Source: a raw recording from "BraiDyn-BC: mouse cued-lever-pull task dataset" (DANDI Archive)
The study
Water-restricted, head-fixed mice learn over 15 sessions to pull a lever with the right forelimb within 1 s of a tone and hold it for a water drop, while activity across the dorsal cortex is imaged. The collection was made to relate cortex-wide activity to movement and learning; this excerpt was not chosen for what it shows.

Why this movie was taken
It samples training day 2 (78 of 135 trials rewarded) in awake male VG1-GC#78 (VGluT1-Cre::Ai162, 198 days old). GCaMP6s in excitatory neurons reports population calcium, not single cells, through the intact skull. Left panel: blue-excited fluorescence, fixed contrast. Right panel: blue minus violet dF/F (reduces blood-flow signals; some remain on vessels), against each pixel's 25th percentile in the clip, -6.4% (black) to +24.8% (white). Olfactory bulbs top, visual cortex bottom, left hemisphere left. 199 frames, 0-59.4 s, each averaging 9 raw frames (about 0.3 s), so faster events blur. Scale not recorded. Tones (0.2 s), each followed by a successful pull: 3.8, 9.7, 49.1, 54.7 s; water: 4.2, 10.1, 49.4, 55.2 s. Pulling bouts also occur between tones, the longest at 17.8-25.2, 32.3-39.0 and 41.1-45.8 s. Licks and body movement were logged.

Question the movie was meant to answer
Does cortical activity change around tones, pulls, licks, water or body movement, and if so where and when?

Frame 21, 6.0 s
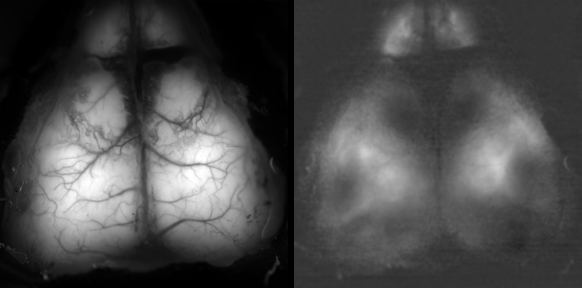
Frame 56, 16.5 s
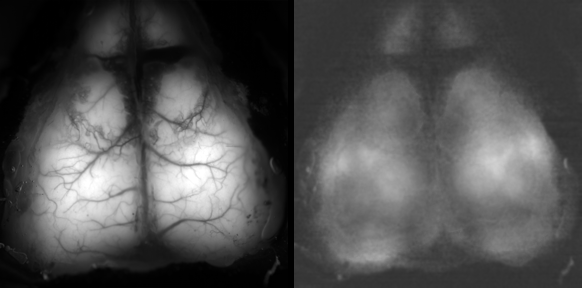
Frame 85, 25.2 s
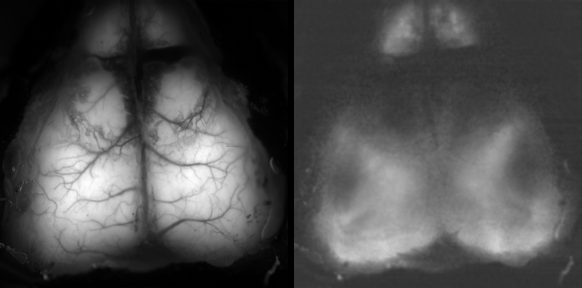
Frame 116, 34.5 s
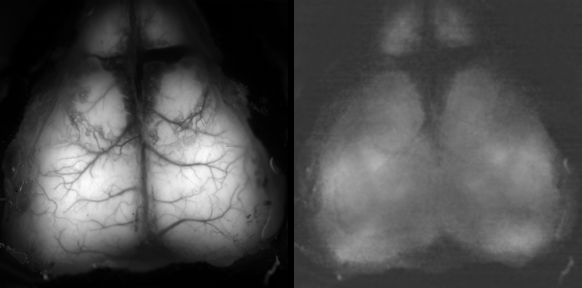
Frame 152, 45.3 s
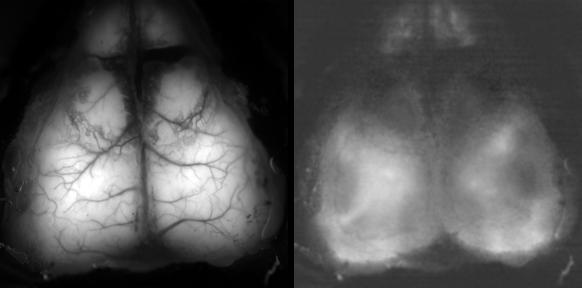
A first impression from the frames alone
The order of shutdown may depend on outcome: cortex switches off from the back after rewarded pulls and mostly from the front after unrewarded ones. After all four rewards visual cortex falls first while more anterior cortex stays active. It is dark with a bright anterolateral band at 6.6 and 13.5 s, the right side is darkest at 52.5 s, and visual cortex is fading first at 57.6 s. After most uncued episodes the reverse happens: frontal or limb cortex is dark while visual cortex is still bright (20.1, 37.2, 40.5, 44.1 and 47.4 s; 25.2 s looks similar). The clear exception is 32.1 s, when visual cortex is deepest after an uncued lick and pull. The notes describe single cases, but the split by outcome is new. My inference is that drinking keeps orofacial sensorimotor cortex active while arousal or visual drive drops, whereas after unrewarded pulling arousal stays high and keeps visual cortex on. Four rewards in one clip cannot exclude chance, slow state drift or licking alone.

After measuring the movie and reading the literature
Visual cortex fades early after drinking; cause unclear
In one minute from one mouse, visual cortex faded before a side-front cortical area after all four rewarded drinks but not after seven unrewarded episodes, and because a similar pattern can follow licking without reward, licking may explain it, though reward itself was not ruled out.

First, what is missing. The claim needs rewarded and unrewarded episodes matched for licking and movement, with pupil. The three rewarded movies hold only one unrewarded lick bout of at least 0.6 s, and pupil is not in the excerpt. The cause is therefore untested.

What is seen is a clean split in one minute from one mouse. As activity falls, visual cortex is below anterolateral cortex in 4 of 4 rewarded episodes (-3.7 to -7.3% dF/F) and above it in 7 of 7 unrewarded ones (+0.6 to +11.6%). It survives blue-only fluorescence, region shifts and coarser averaging, so the subtraction and frame averaging did not make it. The excerpt could exaggerate it, because the uncued episodes cluster at 16-47 s.

The wording "from the back" against "from the front" fails. Frontal cortex fell before visual cortex in 2 of 4 rewarded and 7 of 7 unrewarded episodes, with no difference by outcome (p = 0.20).

After drinking, visual cortex is also below anterolateral cortex in 5 of 5 complete bouts in two other mice. This exceeds chance timing in one mouse (p = 0.03) but not the other (p = 0.16), and visual cortex clearly falls first in only 2 of 5. In a mouse with no pulls and no water in its clip, 2 of 3 longer lick bouts show the pattern (group p < 0.006), so reward is not necessary for it. In the target mouse at rest, 6 of 7 lick-free pulls of 0.9 s or more end with visual cortex above, and visual activity rises with body movement (r = 0.65, 0.74). That half was not seen in other mice (0 of 2).

Several results go against a licking-only account. At the same lag from lick onset, rewarded licks are more negative than unrewarded ones in the main clip (p = 0.018) and in rec_16130971 (p = 0.019), though not in rec_16130759 (p = 0.81). None of four short unrewarded licks in the main clip ended negative. Rewarded bouts are longer, so this may reflect lick duration, but it keeps an outcome effect open.

My inference, about 60%, is that drinking holds probable orofacial cortex up while visual cortex is low, and long movement with little licking keeps visual cortex up in this animal. Outcome itself is about 20% and slow state about 15%.

The nearest paper opened is the source, PMC12307678. It reports quick return of secondary motor cortex, raised somatomotor activity after reward, and visual cortex tracking pupil in an example session. The contrast with unrewarded, lick-only and rest episodes is what remains, a modest new case of behaviour-dependent, area-specific modulation.

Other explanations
1. Outcome itself (success, reward or expectation) lowers VIS relative to AL: about 20%. For: 4 of 4 against 0 of 7 here; same-lag differences in 2 of 3 rewarded movies (p = 0.018, 0.019). Against: no difference in rec_16130759 (p = 0.81), no negative partial reward weight in rec_16130759 or rec_16130971, and the pattern occurs in the mouse that got no water in its clip.
2. Slow state, with uncued episodes clustered at 16-47 s when VIS is high: about 15% as main cause. For: the clustering. Against: signs return at 49-58 s; VIS before water ranged from -4.8 to +5.4, yet all four post-reward differences are negative.
3. Pupil-linked arousal falling after a drink: may act within any of these; untested because pupil is not in the excerpt. The source paper says VISp follows pupil in its example session. Visual drive: task in darkness, camera LEDs and leaked light not excluded.
4. Blood-flow subtraction, averaging, clipping or region choice: under 5%.
5. Gross body movement alone: unlikely here. Bins with movement above 1 gave -2.5 with licking (6 bins) and +4.8 without (5 bins). In rec_16130759 the same comparison reversed (-2.9 with, -6.1 without).

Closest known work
Nearest, opened: PMC12307678 (source). Same: areas return differently after pull and reward, somatomotor staying up and VISp tracking pupil. Left as new: the split between rewarded and unrewarded episode ends in one clip, and the lick-only and rest comparisons.
PMC5883328, opened (passages): running or pupil-linked arousal moves cortical areas in different directions (limb motor and auditory depolarise, V1 depolarises then hyperpolarises, barrel and LM hyperpolarise). Differs: voltage imaging, running, no drinking.
PMC8285666, opened (passages): wide-field imaging of delayed licking with area-specific activation and suppression. Differs: before the lick, not the end of drinking.
PMC7332290, opened (passages): mesoscale imaging of a licking task including V1; no post-drink visual decrease found in passages shown.
PMC9247711 and PMC9671502: abstracts only.
8 of 10 searches used; no identical report found, which is weak evidence of novelty.

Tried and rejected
Strict back-first versus front-first order: not supported. Processing artefact: blue-only, jitter, hemispheres and coarser averaging all agree. Region jitter in the other movies keeps the group signs in 150 of 150 draws. Duration-matched reward test: not possible, one unrewarded bout. My first conclusion that licking clearly beats outcome was weakened by the same-lag test. Regression pooled over mice was not used, as pull and reward signs differ between mice. Regions in other mice were placed by eye.

